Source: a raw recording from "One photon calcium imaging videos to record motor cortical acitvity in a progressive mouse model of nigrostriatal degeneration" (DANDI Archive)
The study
The authors record motor cortical activity repeatedly, at several ages, in control mice and in MitoPark mice, which gradually lose nigrostriatal dopamine neurons, during a reach-to-grasp task.

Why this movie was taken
It is one of many recordings collected to compare ages and genotypes, not chosen for its content. Mouse ncb1855, MitoPark, 18-week age point, moves freely; no reach times are given. Primary motor cortex (M1), opposite the dominant paw, listed as layer 5 intratelencephalic neurons, is seen from the side through an implanted prism lens with a head-mounted one-photon microscope. Viral CaMKII-GCaMP6f labels excitatory neurons and brightens as calcium rises. Left: fluorescence with out-of-focus glow; any blood vessels look dark. Right: same field, dF/F minus its local blur, zeroed at each pixel's 25th percentile, -0.2% (black) to +3.0% (white). Active neurons flash as bright spots; vessel edges can also show with motion or width changes, and field-wide changes are removed. Recorded at 20 Hz, 7 raw frames averaged per frame (about 0.35 s); a 59.45 s excerpt from late in the recording. Fixed contrast; no motion or bleaching correction; scale not recorded; view may be rotated or mirrored.

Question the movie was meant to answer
Which M1 neurons are active in this session, when and where, and does such activity differ with age and dopamine loss?

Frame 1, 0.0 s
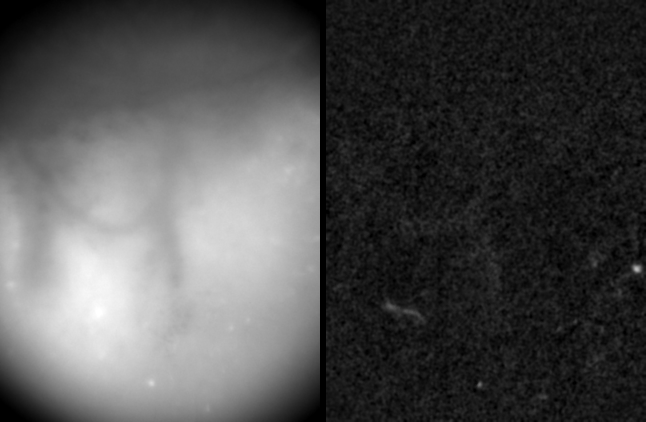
Excitatory neurons of primary motor cortex are being followed in a freely moving mouse. In other work, layer 5 intratelencephalic cells link cortical areas and both striata, helping to shape skilled forelimb movements, while dopamine tunes the striatal and cortical circuits they belong to. By 18 weeks this MitoPark mouse has probably lost much of its striatal dopamine supply (in another cohort, release was reduced at 16 and 20 weeks and rotarod performance at 16 to 18 weeks, PMC6940785), and the study asks whether such loss alters which cells fire and when. When a neuron fires, calcium enters through voltage-gated channels and GCaMP6f brightens; the signal fades over hundreds of milliseconds, so each frame reports recent spiking or bursts rather than single spikes.

At this moment the population is sparsely active. One compact, soma-like spot near the edge of the field is clearly above its baseline and another is weaker, while most labelled tissue is quiet; steadily bright cells in the raw view need not be firing. A thin, bent streak crosses the brightest tissue. It follows a thin, faintly dark line in the raw fluorescence, so a small vessel absorbing less light than usual is at least as likely as calcium in a dendrite or axon. Branching blood vessels shadow the diffuse glow, and the dim zone beyond them may be sparsely labelled or poorly lit tissue. A single frame cannot link this activity to reaching.

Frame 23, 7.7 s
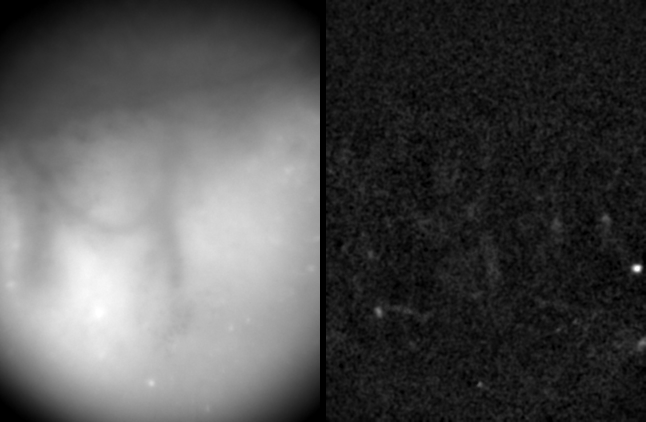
The excitatory neurons fire in two local bouts, with one cell at the field edge much more persistently active. In the brightest tissue a compact neuron flashes from 1.0 s, peaks near 1.4 s and fades by 2.8 s as close neighbours light in turn. A second group there follows from 3.8 to about 5.6 s, again one cell after another. These look like brief bursts in neurons that share some local drive.

The edge cell dips near 2.8 s, rises again by 3.5 s and stays very bright until it starts to decline after about 6 s. GCaMP6f would fade within a second or two of a single burst, so this plateau probably reflects repeated spiking that keeps calcium high. A spot right beside it brightens at 3.1–3.5 s, together with this second rise, but has nearly faded by 4.9 s and only flickers again near 5.6 s. The two may share an onset while only one keeps firing.

A softer patch between the vessels, brightest near 6 s, may be an active neuron below focus or blurred neuropil.

The bent streak weakens and returns along the same path, with a compact spot at one end at 7.3–7.7 s. That spot could be a soma, but chance alignment with a small vessel remains possible.

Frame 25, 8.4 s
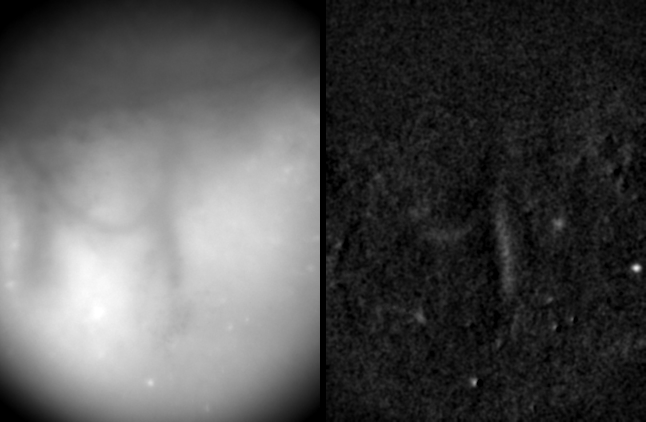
A few neurons briefly raise their calcium, and then the brain shifts under the lens, probably because the animal moves. At 8.0 s a soma-sized spot between the central vessel and the persistently active cell brightens, and it is still lit at 8.4 s. Another spot below it appears and halves in the same interval, consistent with short, separate bursts. The persistent cell stays high and dims only slightly, so it is probably still spiking.

The long band along the central vessel at 8.4 s is probably not neural. The vessel and the steady bright cells shift slightly together, and small spots gain paired bright and dark edges, so tissue displacement best explains the band and these spots.

The bent streak was visible before this shift and is dimmer at 8.4 s, so the shift did not create it. Its ends behave separately: one spot fades as the opposite end brightens. Such a lag is too slow for an action potential travelling along a neurite, so these are probably two cells lying beside the streak.

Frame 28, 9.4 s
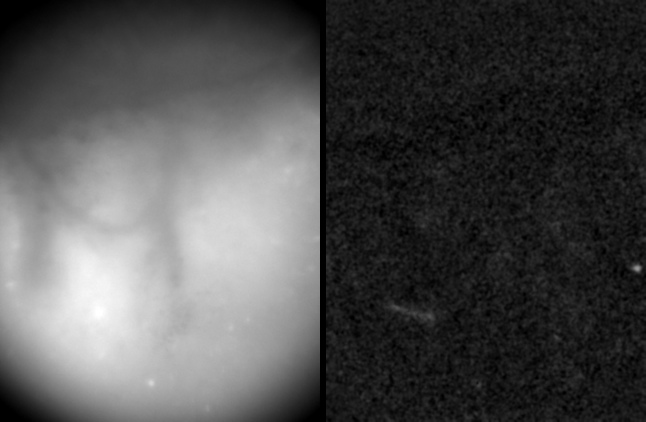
The brain settles back into place, leaving very few neurons above baseline. Displacement peaks near 8.7 s, eases by 9.1 s and is gone by 9.4 s, and the band along the central vessel goes with it, as do the paired edges on the steadily bright cells. This abrupt, shared reversal fits tissue movement better than vessel dilation, which usually relaxes over seconds, or calcium, which would leave a fading tail.

The persistently active cell stays lit but dimmer than at 8.4 s, so it is probably spiking less often. Its neighbour nearer the central vessel dims from 8.7 s and is nearly gone by 9.1 s, ending a burst of about a second.

The bent streak persists and is almost continuous along its length at 9.4 s, while the tissue is back in register. It is therefore not an edge created by this movement. Calcium in a neurite or a change in the blood filling a small vessel could both produce it, and its thin dark counterpart in the raw fluorescence favours the vessel.

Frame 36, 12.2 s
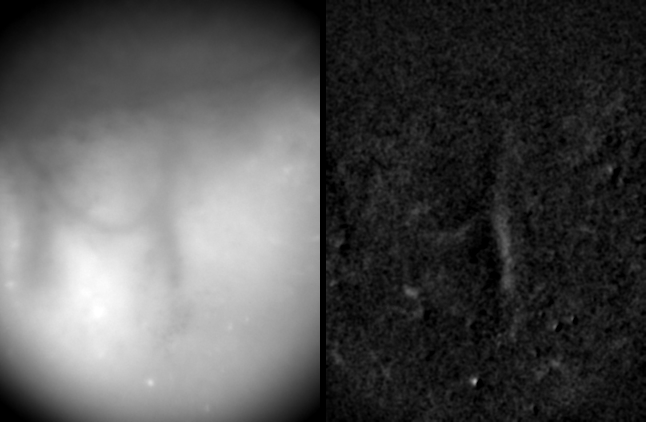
Activity passes from the persistently firing cell to a small cluster in the brightest tissue, the region that also fired in the first six seconds. The persistent cell dims by 10.5 s and is nearly lost by 11.9 s, ending its long plateau, so its repeated spiking has probably stopped and calcium pumps are clearing the remainder. The bent streak also fades from 9.8 to 11.2 s.

Just beside that streak, several spots appear by 10.5 s, one of them where a neuron burst near 1.4 s. Another becomes dominant, peaks around 10.8–11.2 s with a thin tail, and then decays; it may be a soma with calcium entering its proximal dendrite. A further neuron, near the outer vessel, flashes at 11.2 s and is much weaker by 11.9 s. These neighbours are thus active close together but not in lockstep.

Around 10.5–11.5 s the arching vessel is slightly brighter than usual although the tissue is in register, so its width or blood content may be changing too. By 12.2 s the brain shifts again: the central vessel gains a bright band with a dark flank, and steady cells show paired edges. This is probably animal movement, not a new wave of firing.

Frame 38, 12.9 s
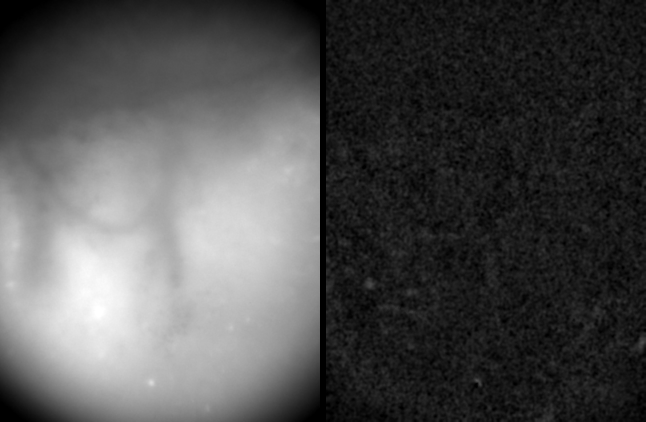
The population falls almost silent as the brain settles back into place. The band along the central vessel is much weaker at 12.6 s and barely detectable by 12.9 s, and the paired edges on the steady cells largely disappear with it. This second quick, shared reversal supports tissue movement over firing or a slow vessel response. A small residual edge on one steady cell suggests that realignment is not quite complete.

In the cluster within the brightest tissue, the remaining active spot fades from 12.2 to 12.9 s. That is consistent with spiking having stopped and calcium being cleared, although the shift may have altered its brightness at first. Beside the outer vessel, another soma-like spot is absent at 12.6 s but visible at 12.9 s, probably the start of a modest burst in a different neuron. A very faint line in the brightest tissue lies exactly along the path of the bent streak, so the streak has dimmed rather than vanished. It outlasts the cluster's firing, which argues against a neurite of these cells. Activity thus remains sparse and staggered, with no field-wide burst following the movement.

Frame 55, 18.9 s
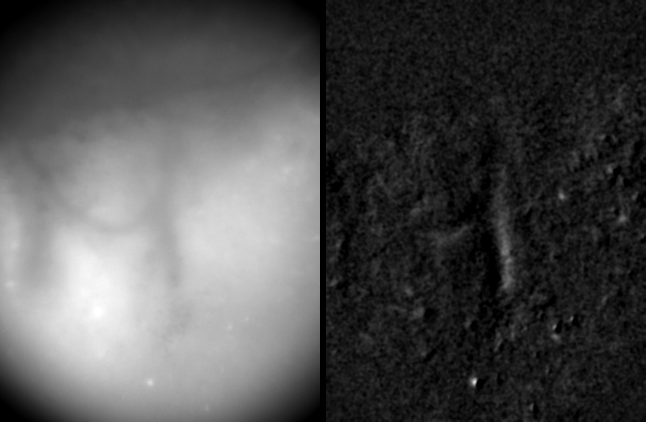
The neurons leave their near-silence in short, local bouts that alternate between the two sides of the central vessel. Just after a small brain shift near 13.6 s, a group far from the brightest tissue is active at 14.0 s. By 15.0 s one compact cell there dominates, then it fades through 16.8 s, as expected when a burst ends and calcium is cleared.

In the brightest tissue, at least four soma-like spots are lit together at 16.1 s. Most weaken by 16.8 s, but one stays stronger, so their bursts overlap without matching. This region was also active in the first six seconds and around 10–12 s, so shared input or local recurrent excitation probably recruits it repeatedly. The bent streak is present at 14.0 s and brightens near 15.4 s as a spot peaks close to one end. That spot is not the one seen there at 7.3 s but lies clearly to one side of it, so different cells border the streak.

Across the vessel, a neuron only weakly lit at 16.1 s flashes strongly at 17.8 s. By 18.5–18.9 s the brain shifts again: the bands along the vessels and the paired edges on steady cells are probably movement, making the weaker spots there unreliable.

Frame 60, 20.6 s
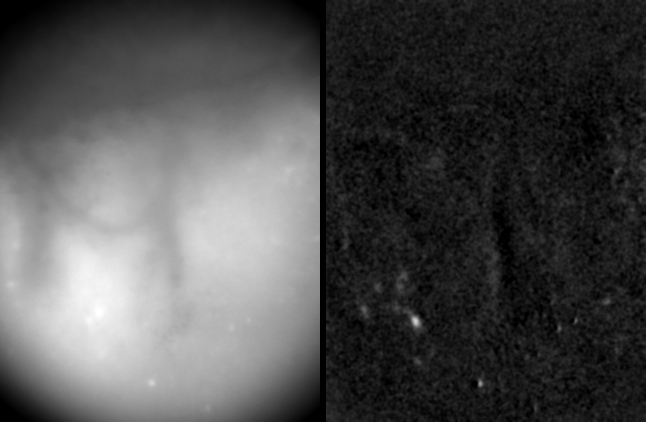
A local group of neurons in the brightest tissue fires again as the brain comes back from its longest displacement so far. The shift strengthens after 18.9 s, holds through 19.9 s and eases by 20.3 s, so the animal probably held a posture or kept moving. By 20.6 s the bright and dark sides of the central vessel and of a steady cell have swapped, suggesting a slight overshoot of the resting position.

The cluster does not follow that reversal, which favours real calcium. Small spots emerge at 19.9 s; a compact neuron then flares by 20.3 s, outshining them, and is already dimmer at 20.6 s while still the brightest. The faint line meeting it is the bent streak, so it need not be this cell's neurite.

This region also fired in the first six seconds and near 11 and 16 s, strengthening the case for shared input or recurrent excitation. Those bouts began while the tissue was nearly still, some soon after a displacement and some well before one, whereas this one begins during displacement, so no fixed link to movement is evident.

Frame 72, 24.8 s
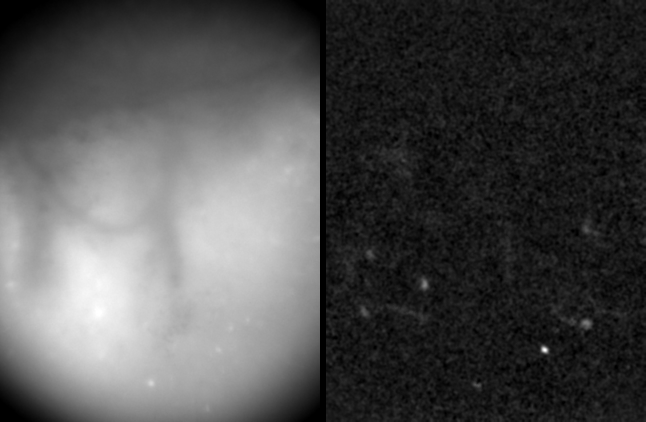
The cluster in the brightest tissue keeps firing and is joined by neurons across the central vessel once the brain is back in register. Displacement continues to 21.0 s and is gone by 21.3 s. The neuron that flared at 20.3 s is much dimmer by then, so its burst has probably ended. Nearby, another soma-like spot flashes at 21.7–22.0 s and fades by 22.7 s, and others follow, one lasting from 23.4 to 24.8 s. This hand-over suggests overlapping but separate bursts.

Across the vessel, a compact neuron only weakly lit at 22.7 s becomes the brightest by 23.4 s, holds through 24.1 s and dims slightly by 24.8 s. It also newly stands out in the raw fluorescence. Its fast rise and plateau imply repeated spiking. A softer spot beside it is clear at 24.8 s with a thin line leading in, perhaps a slightly defocused soma and neurite.

Thin, partly branching lines in the cluster outlast the flared neuron's burst with the tissue still. One of them is the bent streak, so they may include small vessel branches as well as neurites.

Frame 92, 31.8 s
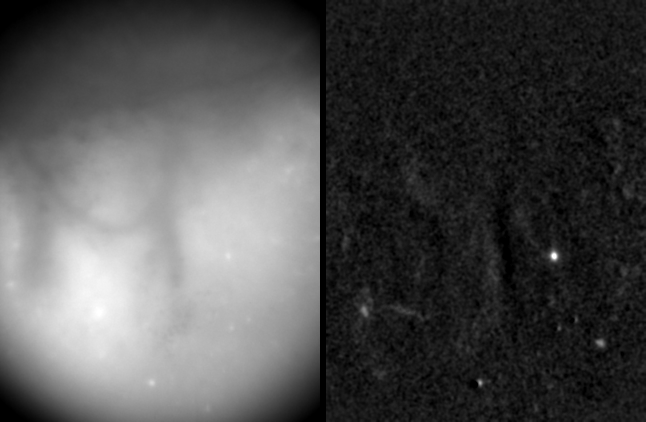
Sustained firing passes from one neuron to another across the central vessel, with only weak, brief spots in between. The compact cell that plateaued by 23.4 s is still bright at 25.9 s, is nearly spent by 27.3 s and then disappears, even from the raw fluorescence, so its spiking has probably stopped. A different neuron, nearer the vessel, emerges at 29.4 s, is intense by 30.1 s and stays so at 31.8 s, now standing out in raw fluorescence too. That implies repeated spiking.

The cluster in the brightest tissue also changes members: separate somata are active near 25.5 and 27 s, and an elongated source beside the outer vessel is lit from about 25 s. All fade by about 28.3 s. Any shared drive thus recruits different cells each time, and by 29 s the cluster is quiet.

The bent streak strengthens by 29.4 s with no soma lit beside it. A spot that brightens near its end from 30.8 s is separated from it by a gap and is neither of the cells seen near that end at 7.3 and 15 s. The streak therefore shows no fixed pairing with one soma.

The vessel's bright and dark sides reverse between 29.4 and 31.8 s, probably tissue movement, whereas the new neuron stays compact and bright.

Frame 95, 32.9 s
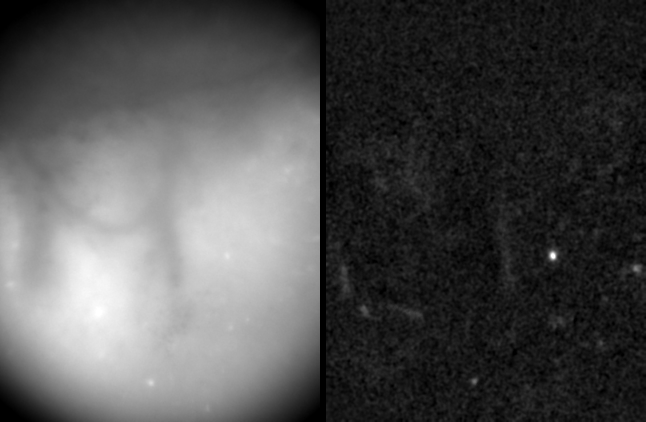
One neuron keeps firing across the central vessel while its neighbours join in and drop out, and the tissue settles. The cell that was intense by 30.1 s stays compact and bright through 32.9 s, a plateau of nearly 3 s that a single burst would probably not sustain, so spiking is probably still replenishing its calcium. A small spot just beyond it appears at 32.2 s and is almost lost by 32.9 s. The softer cell further from the vessel fades steadily as the field-edge neuron that fired so persistently in the first seconds lights again, clear by 32.9 s. Close neighbours thus still fire on separate schedules, and the same cell can return after some 20 s of quiet.

The vessel's dark flank vanishes by 32.2 s, yet the bent streak and the spot near its end persist, so neither depends on movement. The spot dims by 32.9 s while the streak holds, and a gap remains between them, which further separates this soma from the streak.

Faint bands along both vessels at 32.9 s, with a steady cell's bright edge displaced, probably mark a small new shift.

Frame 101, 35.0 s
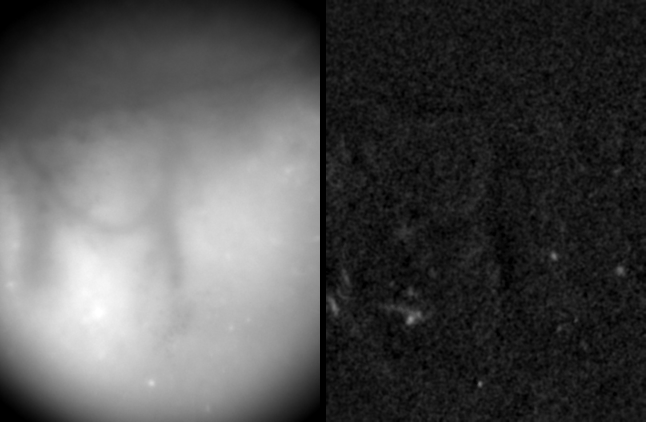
The cluster in the brightest tissue fires another concerted bout, as activity across the central vessel winds down. One soma-like spot emerges at 33.2 s, flares by 33.6 s and peaks near 33.9 s. It lies where a neuron flared at 20.3 s, so the same cell has probably been recruited again. At least two close neighbours are lit at the same time, one of them where the dominant cell fired near 11 s. The neighbours fade together over about a second and the dominant cell more slowly, so a short shared burst has probably ended and calcium is being cleared. A soft glow further along, faintly joined to the cluster at 33.6–33.9 s, may be dendritic calcium or a defocused cell.

The dominant cell's glow spreads over the nearer end of the bent streak, while the streak's far end hardly changes. This contact is therefore weak evidence that the streak belongs to that cell.

Across the vessel, the sustained neuron dims steadily to a remnant, so its spiking has probably slowed or stopped. From 33.9 s the cell beside the edge neuron, which flashed near 3.5 s, takes over, peaks near 34.3 s and weakens. By 35.0 s the vessel's darkened edge suggests a small tissue shift.

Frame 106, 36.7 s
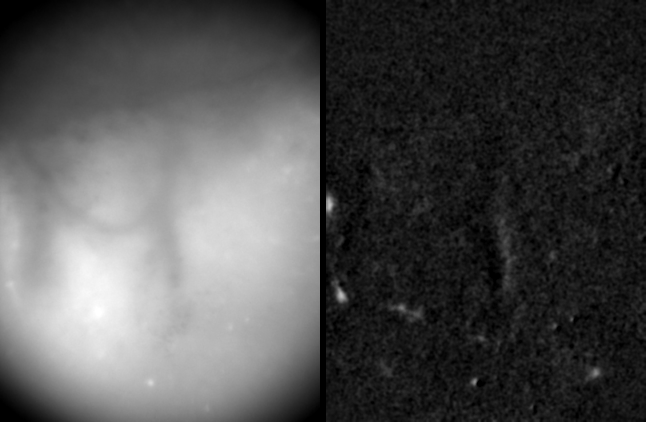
The cluster in the brightest tissue goes quiet as separate neurons far apart begin to fire. The cell that dominated its shared burst fades between 35.0 and 36.0 s, as expected when spiking stops. The bent streak outlasts it and stays bright through 36.4 s. Thin neurites usually clear calcium at least as fast as somata, so this argues against the streak being a neurite of that cell.

Across the central vessel, the last two active cells decline. A softer spot near that vessel's lower end, probably a modest burst, appears at 35.3 s, peaks near 36.4 s and is a little weaker at 36.7 s.

At 36.4 s, two spots near the outer vessel and a third far across the tissue become clear almost together. They appear while the vessel bands are weak, favouring calcium, though a steady cell lies close to one of them. By 36.7 s the central vessel's bright and dark sides have swapped, probably marking tissue movement that follows this onset.

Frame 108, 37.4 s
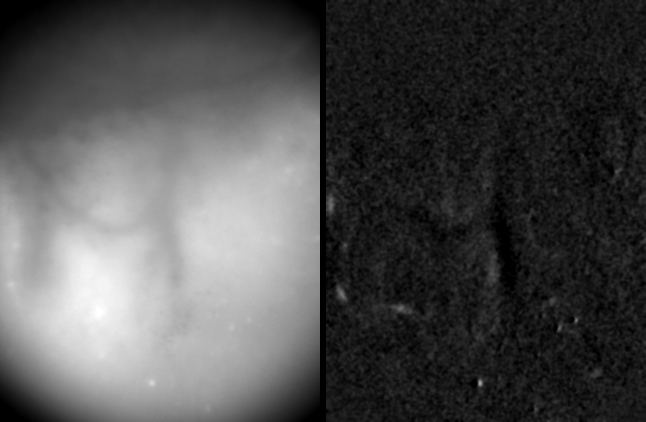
The three widely separated neurons that became active near 36.4 s are winding down, and no new cells clearly take their place. All three lose about half of their signal or a little more between 36.7 and 37.4 s, so their spiking has probably slowed or stopped at much the same time; the cell far across the tissue, which peaked lowest, is now the dimmest. All three are still visible at 37.1 s, when the vessel bands have vanished and the tissue is in register, which strengthens the case for real calcium signals. Similar timing so far apart could reflect a common input, or chance.

The bent streak is also continuous at that still moment and dims only modestly by 37.4 s, mainly toward one end, so it does not share the neurons' decay.

The brain meanwhile swings through its resting position: the central vessel's bright and dark sides reverse between 36.7 and 37.4 s, as steady cells shift and regain paired edges. This back-and-forth is probably animal movement and is too fast for a slow vessel response.

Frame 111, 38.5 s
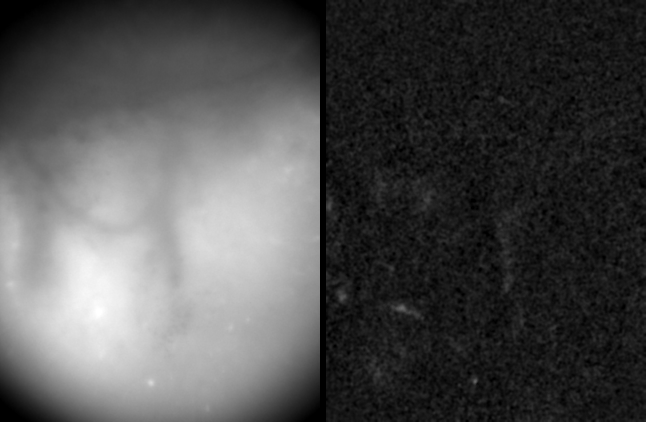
The neurons fall almost silent again as the brain passes back through its resting position. The central vessel's dark flank shrinks from 37.4 to 38.1 s, then gives way to a faint bright band by 38.5 s, while the paired edges on steady cells across the vessel disappear. This is probably tissue settling with a slight overshoot.

The two spots near the outer vessel have both decayed to about a third of their peaks by 38.5 s, so their calcium is still clearing together. A small spot in the brightest tissue shows only at 37.8 s, too briefly to call a burst with confidence.

The bent streak holds nearly steady throughout, as the vessel contrast reverses and with no cell body brightening beside it. A signal that stays raised for seconds without a firing soma fits reduced absorption in a small vessel better than calcium in a neurite, which would need continued entry.

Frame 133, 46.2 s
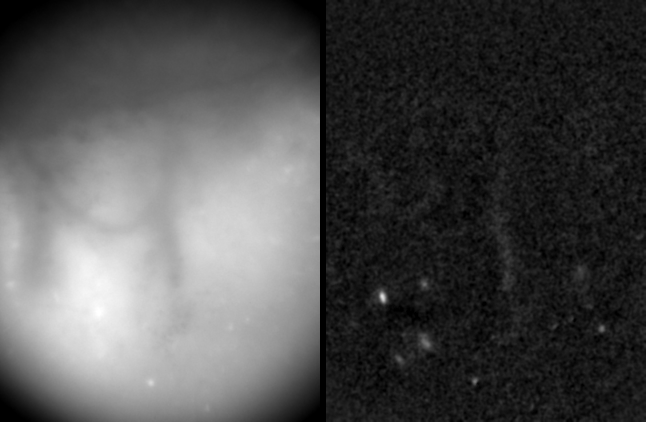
The cluster in the brightest tissue leaves its silence and keeps changing members, so local drive probably lasts for seconds while each neuron fires only briefly. One soma-like spot beside the bent streak is bright at 39.9 s and much dimmer by 40.9 s. Different cells are active at 42.3 s, and another at 43.7 s sits beside a faint arc, perhaps its neurite. By 46.2 s the brightest cell is one that was weak beside a stronger neighbour at 44.8 s, and a second such hand-over occurs below it. Across the vessel, separate cells flash near 40.2 s and 42.7 s.

The surviving spot near the outer vessel brightens from 38.8 s and flares by 39.5 s with the tissue still, so that neuron probably fired again rather than simply clearing calcium.

The bent streak persists through 42.3 s, then fades over 1–2 s while the tissue is nearly still and the cluster stays active. In its place a dark line of the same bent shape remains, continuous with a thin dark line beyond its end in the raw fluorescence. The streak was therefore probably a small vessel segment holding fewer red cells, which has now refilled; a neurite lying over it cannot be excluded.

A strong shift at 44.4–44.8 s, probably animal movement, has partly eased by 46.2 s. The cluster was already active, again showing no fixed link to movement.

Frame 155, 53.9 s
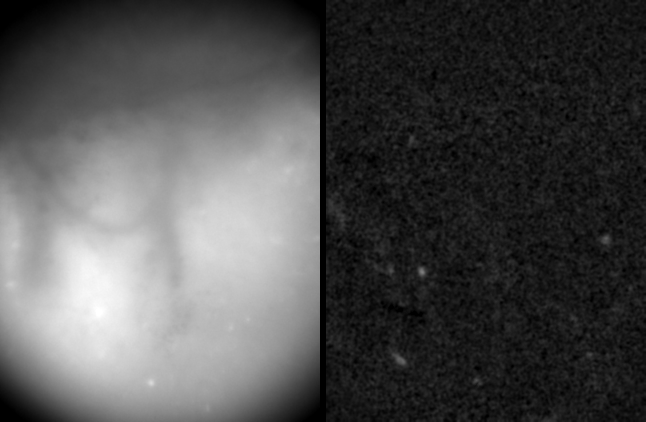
The cluster in the brightest tissue winds down from several active cells to one or two at a time. The cell dominant at 46.2 s fades by 47.6 s while two elongated neighbours persist. Another slender profile, slightly offset from these, then brightens from 48.3 s, peaks at 49.0 s and is weaker at 50.0 s; its shape suggests a soma with its proximal dendrite. By 51.4 s a compact neuron higher in the cluster is bright, as are a cell across the vessel and a cell at the near field edge, at about the place where one fired near 36.4 s. The compact neuron and the edge cell are much dimmer by 53.9 s, when a spot slightly displaced from the compact neuron is lit, probably a neighbour. Shared drive may therefore recruit fewer cells now.

The narrow dark strip in this tissue is the former bent streak. It stays dark throughout, even when the brain is still, and in the raw fluorescence it joins a thin dark line. This is best read as a small vessel absorbing light again, not as an inhibited neurite.

The vessel band at 52.5 s, with edges across the tissue, is probably another movement; it is gone by 53.9 s.

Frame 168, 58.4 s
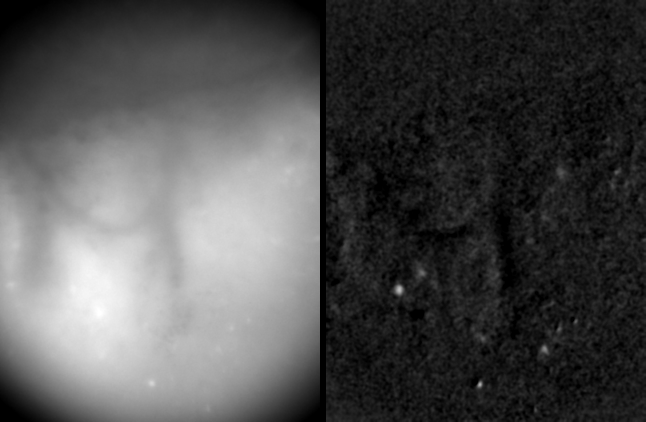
The neurons fall almost silent, then the cluster in the brightest tissue fires again, amid repeated brain shifts. By 54.6 s the compact cell, the slender profile lower down and the cell across the vessel are nearly spent while the tissue is still, so their spiking has probably stopped.

The central vessel's contrast then appears at 55.3 s and reverses by 57.0 s, probably animal movement. The arching vessel, by contrast, stays darker than usual from 55.3 s on, including at 57.7–58.1 s when the tissue is in register. It may have widened or filled with more blood, a slower vascular change alongside the shifts.

A soft patch in the cluster emerges at 57.0 s and sharpens at 57.7 s into a spot with a diffuse skirt, once the central vessel band has gone. The spot occupies the same position as the compact cell at 53.9 s, so that neuron probably fired again, with surrounding neurites or deeper cells adding glow. By 58.4 s it is dimmer and a close neighbour dominates, now visible in raw fluorescence too: another hand-over.

Across the vessel, a cell flashes at 57.0 s and fades by 57.7 s, when a softer spot is lit and then persists. The tissue shifts again at 58.4 s, making edges on steady cells there unreliable.

